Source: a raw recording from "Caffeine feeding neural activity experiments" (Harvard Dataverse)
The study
Five starved, tethered female Drosophila were imaged in 4-min trials before, during and after drinking sucrose alone (one fly) or sucrose with 8 mg/ml (one) or 40 mg/ml caffeine (three). Trials of one fly are repeated measures.

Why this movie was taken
It is an unfed baseline for high-caffeine fly 1, starved 21-23 h, on an air-supported ball, starting 19 min before its feeding trial; no stimulus is listed. All neurons express GCaMP6f (calcium) and tdTomato (anatomy). Top left: two-photon cross-section of the cervical connective (axons between brain and nerve cord), GCaMP green, tdTomato magenta, not motion-corrected; dorsal up (inferred), 0.48 µm/px across. Axons appear as ellipses; the paired giant fibres lie at the dorsal midline. Top right: motion-corrected GCaMP dF/F, black 0 or less, blue 40%, red 100%, orange 200%, yellow 300%, white 400% or more; F0 is this trial's dim frames, and residual motion can mimic signal at edges. Bottom: synchronised side view, head right, scale unknown. 243 frames, 0.986 s each, 0-239.5 s; each averages 16 scans, so fast signals and single steps are not resolved.

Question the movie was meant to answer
Before any feeding, which parts of the connective change in calcium, when, and what is the fly doing then?

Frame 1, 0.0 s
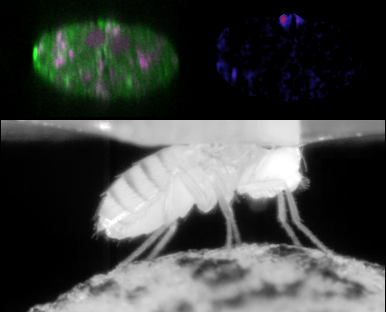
The cervical connective is the fly's neck cable: descending axons carry commands from the brain to the motor circuits of the ventral nerve cord, and ascending axons return signals about the legs and body. Here it is cut optically in cross-section, with the paired giant fibres, the large-calibre axons of the escape pathway, showing as two broad, tdTomato-tinted, GCaMP-poor ellipses beside the dorsal midline. When axons fire, calcium enters and GCaMP6f brightens, so sustained changes in firing should show as dF/F, while single spikes and steps are averaged away. With no food or listed stimulus, this trial asks what a starved fly's connective does on its own, as the reference for the later caffeine trials.

At the start, the fly stands with its legs down on the ball, and a faint blur beneath the head suggests that its proboscis is already moving; one frame cannot show whether it is walking. Most of the connective is near baseline, including the giant fibres. The exception is a pair of spots at the dorsal edge, between and above the giant fibres, reaching roughly 75% dF/F. Their near symmetry suggests matching left and right axons already active, though edge motion could contribute. Weaker signal along one lateral margin is less certain for the same reason.

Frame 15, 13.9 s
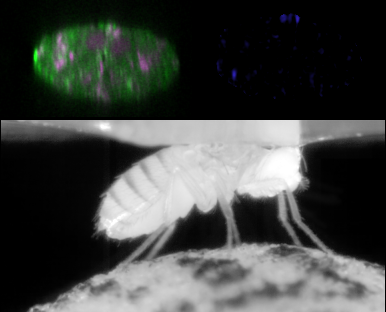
The fly stands quietly but keeps moving its proboscis without any listed food. Its legs hold their positions and the ball stays put, so it is not walking at the sampled moments. The proboscis extends well below the head at 4.9 s, retracts, protrudes a little at 8.9 s, extends again at 11.9 s and is back in by 13.9 s, blurred where it moves within a frame. Hunger could make these spontaneous extensions more likely, but this movie does not test that.

The paired dorsal axons peak near 100% dF/F at 1.0 s, lose most of their calcium signal by 4.9 s and regain a weaker one at 13.9 s. They are near baseline during both large extensions, so their calcium does not simply follow proboscis position; a delayed relation remains possible. The giant fibres stay quiet. One small ventrolateral spot stays raised throughout, unrelated to each extension, and could be steady activity or residual misalignment.

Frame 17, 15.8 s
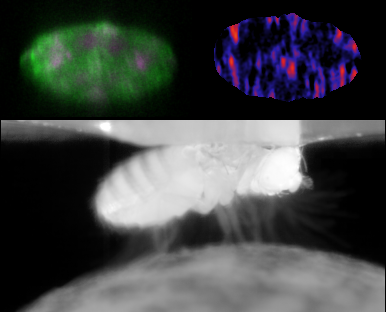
The fly breaks from standing into vigorous leg movement, almost certainly walking, and many connective axons become active with it. By 14.8 s all the visible legs are smeared and the ball's surface pattern is lost to rotation; at 15.8 s both still move and the abdomen is held higher. Individual steps and walking direction cannot be read.

Calcium rises within the same frame as movement onset, then strengthens by 15.8 s to about 100% dF/F in central, lateral and ventral axons on both sides. The further rise may reflect continued firing plus GCaMP6f's summation of spikes. These axons probably mix descending drive with ascending leg and state signals, known from other work to accompany walking; one-second averaging cannot show which leads. The giant-fibre regions stay dark, so this is not a uniform brightening. Raw axon profiles blur and shift as the fly moves, making edge spots less secure than the broad, bilateral pattern. The paired dorsal axons no longer stand out, so they do not simply track leg movement.

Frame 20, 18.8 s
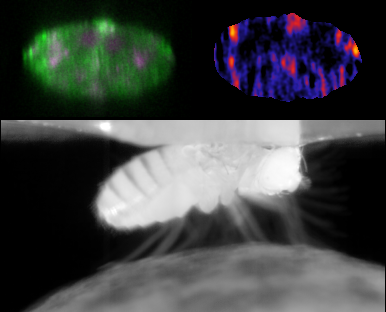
The fly keeps walking, and a narrow spot on the dorsal midline, then the pair flanking it, add to the connective activity that came with movement onset. All the visible legs change posture and smear throughout, with the forelegs also sweeping ahead of the head. The ball's surface is streaked at 17.8 s but shows clearer patches at 18.8 s, so it may be turning more slowly by then.

Central axons hold near 100% dF/F and ventral ones somewhat lower, consistent with sustained firing during the bout. The narrow midline spot, above and between the giant fibres, reaches about 100-125% at 16.8-17.8 s, a second or two after the central axons. Only at 18.8 s does the signal broaden, as the flanking pair climbs to about 65-105%. The raw GCaMP profile brightens too, favouring a real calcium rise. Two groups may therefore overlap here: midline axons recruited during walking, and a pair whose earlier activity while standing rules out a pure walking signal. Slow summation, recruitment of further axons or a changing body state could explain the delays.

Dorsolateral spots on both sides reach about 200%, though the outermost could be edge motion. The giant fibres remain dark, giving no sign of escape-pathway activity.

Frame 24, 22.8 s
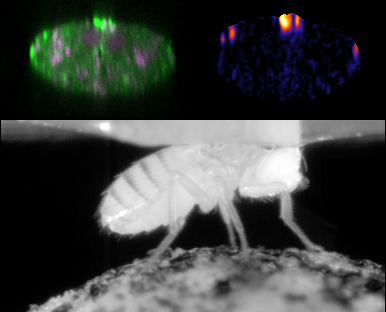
The fly stops walking and its connective splits: axons active during the bout fall quiet, while the dorsal pair flanking the midline climbs. The ball and legs are still blurred at 19.8 s. By 20.8 s the ball and the middle and hind legs are still, but foreleg movement continues ahead of the head; these legs are nearly settled by 22.8 s. Central and ventral calcium drops as walking ends and is near baseline by 22.8 s, as expected if walking-related firing stops and GCaMP6f decays over a second or so.

The paired dorsal axons instead jump to about 200-280% dF/F in the last second of walking and reach 400% on the stronger side at 21.8-22.8 s, with bright raw profiles. Slow decay cannot explain a rise that continues after walking stops, so firing probably continues or grows; a stopping signal, changed posture or lingering arousal are possible causes. In other flies, some descending axons near the giant fibres and at the connective's lateral extremities are active at rest (PMC9605690). Here too, a spot at one far lateral margin rises with the pair. The dorsolateral spots of the walking pattern persist, some fading. The giant fibres stay dark.

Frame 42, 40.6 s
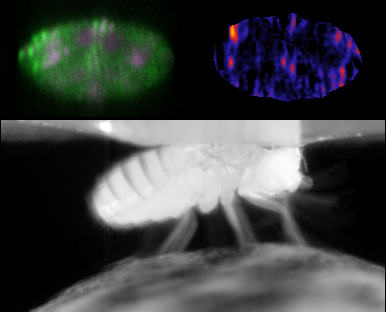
The fly rests for about 15 s, its post-walking calcium signal fades, and then a new movement bout reactivates the connective. The stronger member of the dorsal pair remains near 200% dF/F at 25.7 s, about 5 s after the ball stopped, and the pair nears baseline by 28.7 s. That outlasts GCaMP6f decay alone, so firing probably wound down slowly. The legs hold the same stance throughout this decline, which weakens static leg posture as its cause; lingering arousal or a post-stop signal fits better. The dorsolateral spots are gone by 25.7 s.

The proboscis protrudes slightly below the head at 31.7-37.6 s. The dorsal pair rises to nearly 100% at 32.7 s, soon after it appears, but fades over the next four seconds while the protrusion persists, so again there is no fixed link to proboscis position.

By 40.6 s the legs and ball blur, the forelegs sweep ahead of the head and the abdomen lifts, probably as walking resumes. Central and lateral axons rise in patches, and the narrow midline spot to about 75% while the pair flanking it stays low. The giant fibres stay dark. The raw section is shifted and smeared, so the bright dorsolateral spot is less certain.

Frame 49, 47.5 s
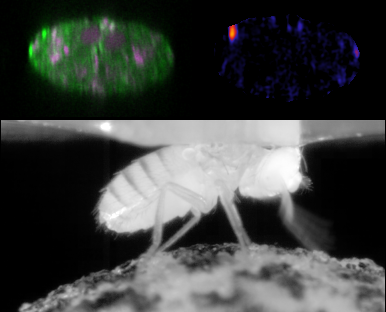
The fly walks for a few more seconds, then plants its middle and hind legs while its forelegs keep sweeping below and ahead of the head, possibly rubbing in grooming. The legs and ball blur through 44.5 s, confirming the walking suspected earlier; the ball is still by 45.5 s. Central and ventral axons are mostly near baseline by 45.5-46.5 s despite the foreleg movement, so their broad activity follows walking more closely than foreleg motion.

During walking a single narrow spot on the dorsal midline reaches about 230% dF/F at 42.6 s, with a bright raw profile. It lies in the gap between the paired axons that surged after the first bout, so it is probably a different axon or bundle, and it falls as walking ends. The pair itself reaches only about 70-110% at 45.5 s and is nearly quiet by 46.5 s. Stopping with sweeping forelegs gave a far larger surge before, and the two bouts were similarly long, so changing internal state is a likelier reason for the difference.

One dorsolateral spot stays near 200% as the forelegs move. The steadier section makes motion blur a weaker explanation, so a foreleg-related axon is possible, though a shifted neck could still cause misalignment. The giant fibres stay dark.

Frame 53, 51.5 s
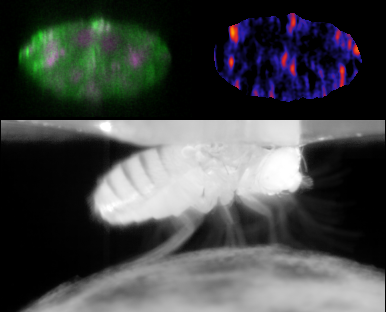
The fly switches from standing foreleg movements to a new walking bout, and its broad connective activity returns. The ball and the middle and hind legs are still at 48.5 s; by 49.5 s they are smeared and the abdomen has lifted. Calcium rises in that same frame, then strengthens to about 100% dF/F or more in two near-midline central spots and in lateral axons, with weaker ventral ones, on both sides. This third onset supports a repeatable walking-related pattern, probably mixing descending drive with leg feedback. The giant fibres stay dark.

The two dorsal groups separate again. The flanking pair reaches about 70% at 48.5 s, before visible walking and with a steady section, and its stronger member nearly fades out by 50.5 s. The narrow midline spot climbs instead during walking, to about 120% at 51.5 s. The pair's early rise could reflect arousal or preparation to move, but one instance cannot establish that.

The dorsolateral spot stays near 200% through the change. Foreleg movement also continues, so the foreleg link remains possible, as does residual misalignment.

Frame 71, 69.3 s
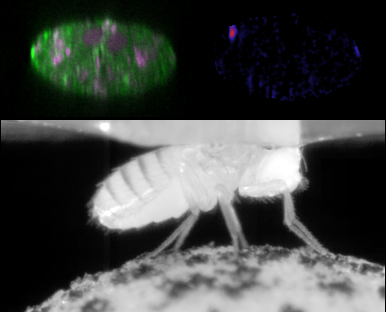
The fly alternates brief walking with standing, and its connective follows, though not in strict proportion to movement. The ball and the middle and hind legs are still at 54.4, 60.4 and 69.3 s, when most central and ventral axons are near baseline. At 57.4 and 66.3 s the legs smear and broad calcium returns, although 57.4 s falls between two stronger seconds of the same bout. At 63.3 s the ball and legs are strongly blurred while central calcium is only about 25-35% dF/F. The fly was still one second earlier, and the signal builds to about 100-140% by 65.3 s, so this is a bout's start, before GCaMP6f has accumulated or drive has grown.

The narrow midline spot rises with walking, to about 110-130% at 65.3-66.3 s. The dorsal pair is quiet in the stands apart from a brief, one-sided rise as the ball stops at 67.3 s, so the large rise after the first bout does not recur here.

The dorsolateral spot outlasts movement. It is near 170% at 60.4 s, just after a foreleg sweep, fades to about 50% by 62.3 s with the legs planted, regains about 190% in the next bout and falls to about 90% by 69.3 s. This slower fall than in the central axons suggests lingering firing, though walking and foreleg motion remain confounded and misalignment is possible. The giant fibres stay dark.

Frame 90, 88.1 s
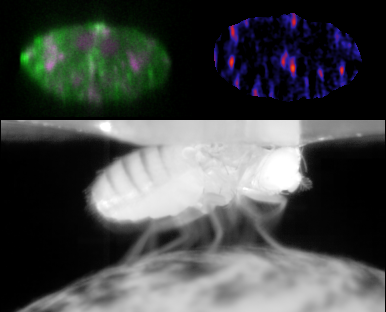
The fly rests, walks again with a brief stand between bouts, and passes a droplet, while its dorsal pair surges around the stand. The connective is almost silent at 72.2-75.2 s while the legs stay planted. At 79.2 s the legs and ball blur, and central, lateral and ventral axons reach roughly 75-115% dF/F. By 82.1 s these are near baseline although the ball and forelegs still move, so the fly may be slowing.

The dorsal pair reaches about 100-230% at 81.2 s, sinks to about 65% as the ball spins fast at 83.1 s, and regains about 240% at 84.1-85.1 s as the ball comes to rest. At 84.1 s the abdomen stretches backward with a round droplet at its tip, probably excreta; by 85.1 s the droplet is gone and the abdomen bends down. Bright raw profiles and a steady section favour a real signal. The rise began three seconds before the droplet, so excretion is not its sole cause, though stopping, abdominal effort and arousal coincide. The far-lateral spot rises and dips with the pair, as after the first bout. At 88.1 s walking restores the broad pattern and the narrow midline spot, near 100%, while the pair falls to about 40-65%.

The dorsolateral spot disappears at rest and returns with movement, lingering into the stand. This suggests a slowly fading state signal, though shifted posture could misalign it. The giant fibres stay dark.

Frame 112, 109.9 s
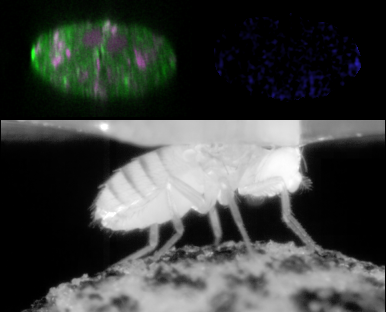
The fly finishes one movement bout, makes more and then settles, and its lateral axons again follow a different course from its walking-related ones. At 91.0-92.0 s the legs and ball are heavily smeared, yet the central spots reach only about 50-60% dF/F. At 99.0 s, with the ball less blurred, they reach 90-105%. The earlier bout had already run for about three seconds, so signal build-up cannot explain its weakness; these axons do not simply scale with movement and may carry particular commands or feedback. They are near baseline in the stand at 95.0 s and falling, at about 40%, at 105.9 s.

The dorsolateral spot and one at the opposite lateral margin stay near 200% at 105.9 s, with the middle and hind legs planted but the forelegs sweeping ahead of the head. The forelegs are down by 106.9 s, and both spots then fade over about three seconds, while the central axons are quiet within one. This keeps the foreleg link open, although lingering firing after walking, or edge misalignment, remains possible.

The narrow midline spot reaches about 150% during walking at 102.9 s. The stronger member of the dorsal pair stays below about 45% in these bouts and is silent after the last, so the pair's surge is not obligatory. The giant fibres stay dark.

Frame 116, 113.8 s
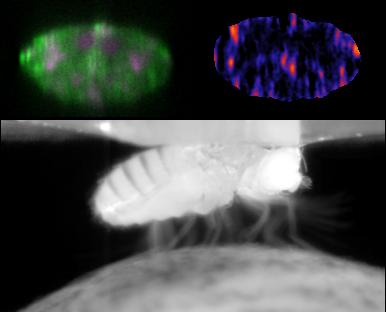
The fly breaks from standing into sustained walking, and this onset, starting from a nearly silent connective, shows how the activity builds. The legs and ball are still at 110.8 s; by 111.8 s both are smeared and stay so through 113.8 s. The two central spots and several lateral and ventral axons on both sides rise in the first moving frame, the central pair to about 75% dF/F, and central and lateral axons then reach 100-150% by 113.8 s. Continued firing with GCaMP6f summation, or growing drive and leg feedback, could produce this climb.

The dorsolateral spot, absent at 109.9 s, climbs to about 175% over the same three seconds, as does the opposite lateral margin. With forelegs sweeping ahead while all the legs move, walking, foreleg motion and arousal cannot be separated, and the shifted section leaves these edges less certain.

The dorsal pair shows only a faint rise at 110.8 s, as the proboscis extends, too weak to call preparation; its stronger member is then silent. The narrow midline spot reaches about 90% at 113.8 s, about two seconds behind the central axons. The giant fibres stay dark.

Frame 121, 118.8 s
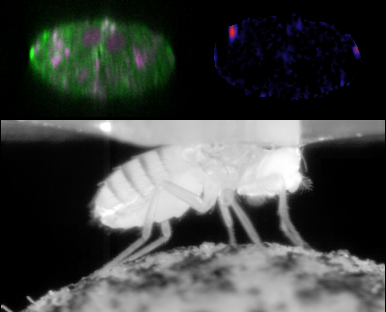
The fly stops walking, and its connective shuts down in three stages that separate walking, stopping and foreleg-related candidates. Walking continues through 115.8 s; by 116.8 s the ball and the middle and hind legs are still, and central, lateral and ventral axons have already fallen sharply, reaching near baseline at 117.8 s. Their firing probably ended with the bout, leaving only GCaMP6f decay.

The dorsal pair, whose stronger member is nearly silent during walking while the narrow midline spot stands at about 115% dF/F, rises as the fly stops. At 116.8 s it reaches about 200% on one side but only 80% on the other, then fades within two seconds. This post-walking surge is far briefer than the first, after a bout of similar length, so bout length alone does not set its duration; internal state might.

The dorsolateral spot and the opposite lateral margin stay raised, the former near 200%, while the forelegs sweep ahead of the head, and weaken at 118.8 s once these are planted. With the section now steady, this strengthens the foreleg link, though slow decay after walking still fits. The proboscis protrudes slightly at 118.8 s without a matching rise, and the giant fibres stay dark.

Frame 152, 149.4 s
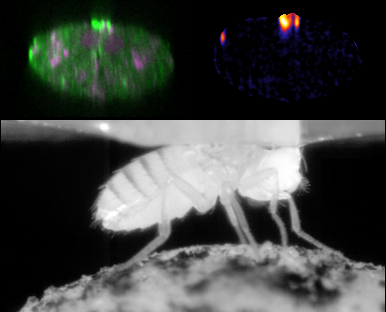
The fly makes several short movement bouts with long spells of lifted forelegs, then stands with its dorsal pair strongly active and most of the connective near baseline. At 128.7 and 134.6 s all legs and the ball blur, and central and lateral axons again reach about 85-90% dF/F.

The dorsal pair rises briefly at 119.8 s, to about 65-120%, as the fly stands with its proboscis out, then stays mostly quiet. After the last bout, at 145.5 s, its stronger member is silent for two seconds while the forelegs still move ahead of the head. It starts at 148.5 s, when the forelegs come down, and the pair reaches about 250-390% at 149.4 s with bright raw profiles and a steady section, so ongoing firing is likely. The surge is thus not a direct after-effect of stepping; settling into a full stand or a change in arousal could trigger it. The far-lateral spot rises with the pair once more while the usual dorsolateral spot is silent, so these are different axons.

The dorsolateral spot on the opposite side reaches about 155% at 136.6 s and 100% at 142.5 s, as forelegs sweep at head height. At 139.5 s the forelegs are held out nearly still and the lateral spots are silent. Foreleg movement, not posture, may therefore recruit it. The giant fibres stay dark.

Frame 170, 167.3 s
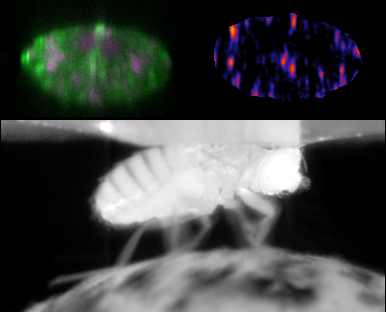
The fly finishes its post-walking surge, then alternates two walking bouts with quiet standing and proboscis extension. Its dorsal pair still reaches about 110-170% dF/F at 152.4 s and is nearly silent by 155.4 s, while the stance barely changes, so its firing probably wound down without a leg movement to end it.

The proboscis is partly out at 152.4 s and well extended at 155.4 and 164.3 s, when nearly the whole connective is at baseline. This fits known anatomy: proboscis motor neurons sit in the brain's subesophageal zone and need no command through the neck. Ascending axons that follow proboscis extension are known in other work (PMC10076225), but none stands out here.

As legs and ball blur from 158.3 and 166.3 s, the broad central and lateral pattern returns, reaching a similar 110-145% in both bouts, at 159.3 and 167.3 s. The narrow midline spot joins each time, at about 130-160%, while the stronger member of the pair stays silent and no surge follows the first bout.

One dorsolateral spot stays at 220-230% at 161.3-162.3 s, after walking and then foreleg movement have stopped, and fades to about 40% by 164.3 s. It lies medial to the 149.4 s spot, supporting two different axons; slow decay fits better than a direct foreleg signal. The giant fibres stay dark.

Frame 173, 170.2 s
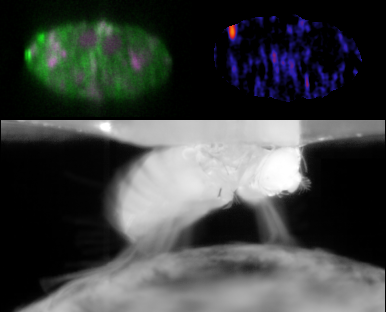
The fly changes from walking to a different movement: its abdomen curls downward with the hind legs working beneath it. At 168.2 s some leg postures are readable although the ball is still streaked, and the central, lateral and ventral axons have fallen to less than half, from about 125% to 50% dF/F in the central pair, so ball motion and this activity separate again. From 169.2 s the legs and abdomen smear. The central pair returns to about 90%, then weakens into a low, diffuse rise near 50% by 170.2 s. Vigorous leg motion therefore recruits these axons less here than at 167.3 s, perhaps because pushing, turning or abdominal grooming uses other pathways; the side view cannot decide.

The narrow midline spot falls from about 130% to 10%, and the stronger member of the dorsal pair is silent as the abdomen curls, so abdominal bending alone does not drive the pair's surge. The dorsolateral spot holds near 180-200% throughout, favouring a sustained movement or arousal signal over one tied to leg posture. The giant fibres stay dark.

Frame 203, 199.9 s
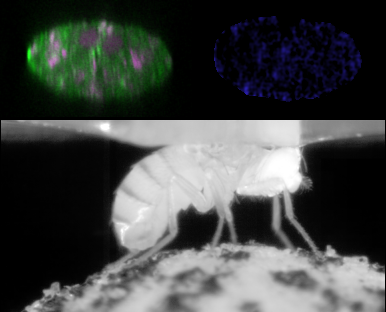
The fly keeps moving with its abdomen curled toward the ball, then stands still, and its connective falls nearly silent. Legs and ball blur at every moment from 175.2 to 195.0 s. This could be walking in an unusual posture, pushing against the ball, grooming the abdomen or probing as in egg-laying; the side view cannot decide.

This movement recruits a different mix of axons. The central axons stay at roughly 30-60% dF/F, but the lateral axons on both sides, typically 75-95% in straight walking, fall to about 15-20%. The narrow midline spot is strong instead, at about 65-170% with bright raw profiles until 193.0 s. It drops below 30% at 194.0-195.0 s although the curl and leg motion continue, and returns to about 180% at 196.9 s, so neither posture nor movement alone sets it; changing effort or a steering command might. The flanking dorsal pair shows no surge throughout, its stronger member near zero, which confirms that the two dorsal groups are separate. No surge follows at 199.9 s with the legs planted.

The dorsolateral spot nearly vanishes at 175.2 s, despite blurred forelegs, and returns only partly afterwards, to about 75% at most. This weakens both its foreleg link and my sustained-movement reading at 170.2 s. The giant fibres stay dark.

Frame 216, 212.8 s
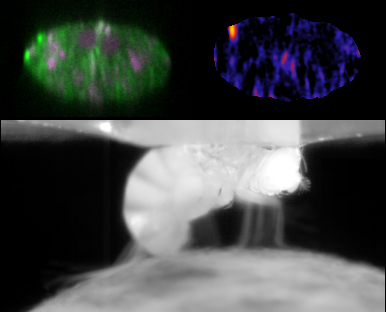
The fly rests with its connective almost silent, extends its proboscis, then starts a new movement bout that recruits only part of the earlier walking-related pattern. The proboscis protrudes at 203.9 s and further at 205.9 s without a matching calcium rise, and the legs stay planted, again consistent with control within the brain.

From 206.8 s the legs and ball blur and the abdomen curls strongly downward, as in the previous bout. The central pair reaches about 85-105% dF/F at 207.8 s and then holds roughly 50-85%, with weaker, patchy lateral and ventral activity, even as the ball blurs heavily. Drive or leg feedback may therefore differ in this curled posture. The narrow midline spot peaks at about 130% at 209.8 s and is down to about 30% by 212.8 s, while the dorsal pair stays low.

The dorsolateral spot holds about 230-270% from 208.8 s, matched by a bright raw GCaMP profile absent at rest. This makes misalignment a poor explanation here; an axon carrying a movement or arousal signal is likelier. It was weak in the previous curled bout, so the posture itself does not set it. The giant fibres stay dark.

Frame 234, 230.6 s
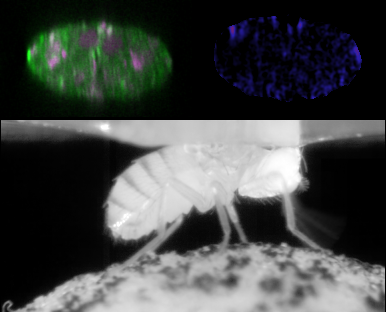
The fly straightens out of its abdominal curl into ordinary-looking walking, and its connective regains the broad walking pattern. While the abdomen stays curled at 215.7 s, the central axons reach only about 60% dF/F and the lateral ones less, despite blurred legs and ball. At 218.7 s, as the abdomen uncurls, the lateral axons on one side are still near 15%; at 221.7 s central and lateral axons reach about 120-140%, with the abdomen raised and all legs moving. This contrast within continuous movement supports different descending drive or leg feedback in the curled posture, though effort or speed could also differ.

The broad pattern dips to about 40-45% at 227.6 s, recovers for a second and is nearly gone by 230.6 s, when the fly stands. The narrow midline spot does the opposite of the lateral axons: about 100% in the curl at 216.7-217.7 s, but only 35-45% in straight walking at 221.7-224.7 s, so it is not a fixed part of the walking pattern. The dorsal pair stays below about 80%, with no surge at 230.6 s.

The dorsolateral spot dips to about 120% at 219.7 s, regains about 200%, then falls to about 60% at 230.6 s while a foreleg still sweeps ahead of the head. This favours a movement or arousal signal over a foreleg one. The giant fibres stay dark.

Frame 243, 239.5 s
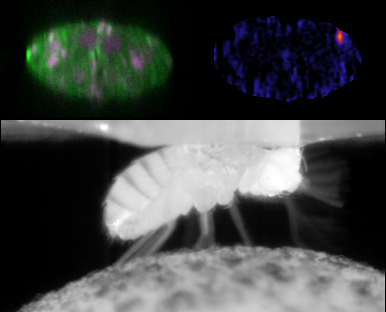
The fly ends the trial in short, stop-start movements with forelegs repeatedly sweeping ahead of its head, and its connective responds in fragments. Vigorous leg motion at 231.6 and 234.6 s brings the central pair to about 75-115% dF/F. Between them, at 233.6 s, the middle and hind legs are planted and that pair falls to about 45%, while the dorsal pair reaches about 70-140% with brighter raw profiles, then mostly fades by 235.5 s: another brief, smaller rise on stopping. Ball motion at 235.5 and 237.5 s recruits little broad activity, perhaps because these movements are small.

At 238.5-239.5 s the forelegs sweep high ahead of the head and the other legs shift, yet the usual dorsolateral spot fades to about 10%. The spot on the opposite side instead reaches about 130-150% with a matching raw GCaMP spot. The same happened during high foreleg sweeps at 136.6 and 142.5 s, so it is probably an axon tied to foreleg movement at head height, perhaps grooming. Descending axons that encode head grooming in other flies lie mostly ventrally (PMC9605690), so it need not be one of those.

The giant fibres stay dark. This baseline thus contains large, state-dependent calcium changes without feeding, which later caffeine trials must exceed or reshape.

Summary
The cervical connective carries descending commands from the brain and ascending leg and body signals to it. In this unfed fly, separate axon groups in it followed behaviour differently. At rest it was almost silent (72-75, 109.9 s), even when the proboscis extended (155.4, 164.3 s). From the first clear bout at 14.8 s, walking repeatedly raised calcium in two central spots and in lateral and ventral axons on both sides, often to about 100% dF/F within one to three seconds. These fell within a second or two of stopping, as expected if firing ended and GCaMP6f decayed.

Two dorsal groups behaved differently. A narrow spot on the dorsal midline rose during movement, often a second or two after onset, and was strong while the abdomen was curled (172-193 s). The pair flanking it was mostly low in movement and surged around or after stopping, most strongly at 19.8-25.7, 84-85 and 149-152 s, together with a far-lateral spot, but not after every bout. The usual dorsolateral spot rose in many movements and outlasted them by two to three seconds. While the abdomen was curled, the lateral axons dropped out. At 84.1 s the fly passed a droplet, probably excreta. The giant fibres stayed dark; being GCaMP-poor and averaged over a second, they could hide single spikes.

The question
Partly. The movie shows where and when: central, lateral and ventral axons rise with walking (14.8-18.8, 49.5-51.5, 111.8-113.8 s) and fall at rest (116.8-118.8 s). The midline spot rises within bouts (42.6, 102.9, 159.3 s). The flanking pair rises around or after stopping (19.8-22.8, 84.1-85.1, 149.4 s). Dorsolateral spots accompany walking or foreleg sweeping, inconsistently. Strong movement can come with weak calcium, either because a bout has just begun (63.3 s) or within one (91-92 s).

It cannot show whether the axons descend or ascend, which lead movement, or which steps they follow. The shifting section during walking (40.6, 167.3 s) makes edge spots less secure. One fly in one trial gives a baseline, not a measure of caffeine's effect.

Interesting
1. *A dorsal pair surges around some stops and not others, while the midline spot between its members follows movement.* The pair could carry a stopping, settling or arousal signal; in other work, some descending axons near the giant fibres and at the lateral extremities are active at rest (PMC9605690), and ascending "brake" neurons halt walking (PMC11446846). I am confident that the two groups differ, since they also separate in another unfed trial of this fly, but not of their meaning. Test: record identified dorsal axons with faster imaging and ball tracking, then silence them and measure stopping.

2. *Abdominal curling loses the lateral axons but keeps the midline spot, and straightening reverses this* (172-193, 215.7-224.7 s). Lateral axons fell from typically 75-95% to about 15-20% in the first curl, less so in the second. Pushing, grooming or egg-laying-like probing may use other pathways; lower effort could also explain it. Moderate confidence, from two curled bouts. Test: compare curled and straight bouts matched for ball speed.

3. *The dorsolateral spot opposite the usual one lights when the forelegs sweep at head height* (136.6, 142.5, 238.5-239.5 s), but much less when raised forelegs are nearly still (143.5 s). It may carry a command or feedback for one foreleg or for head grooming. Moderate confidence, as it recurs and raw GCaMP shows a matching spot. Test: film both sides, score grooming, and label single axons.

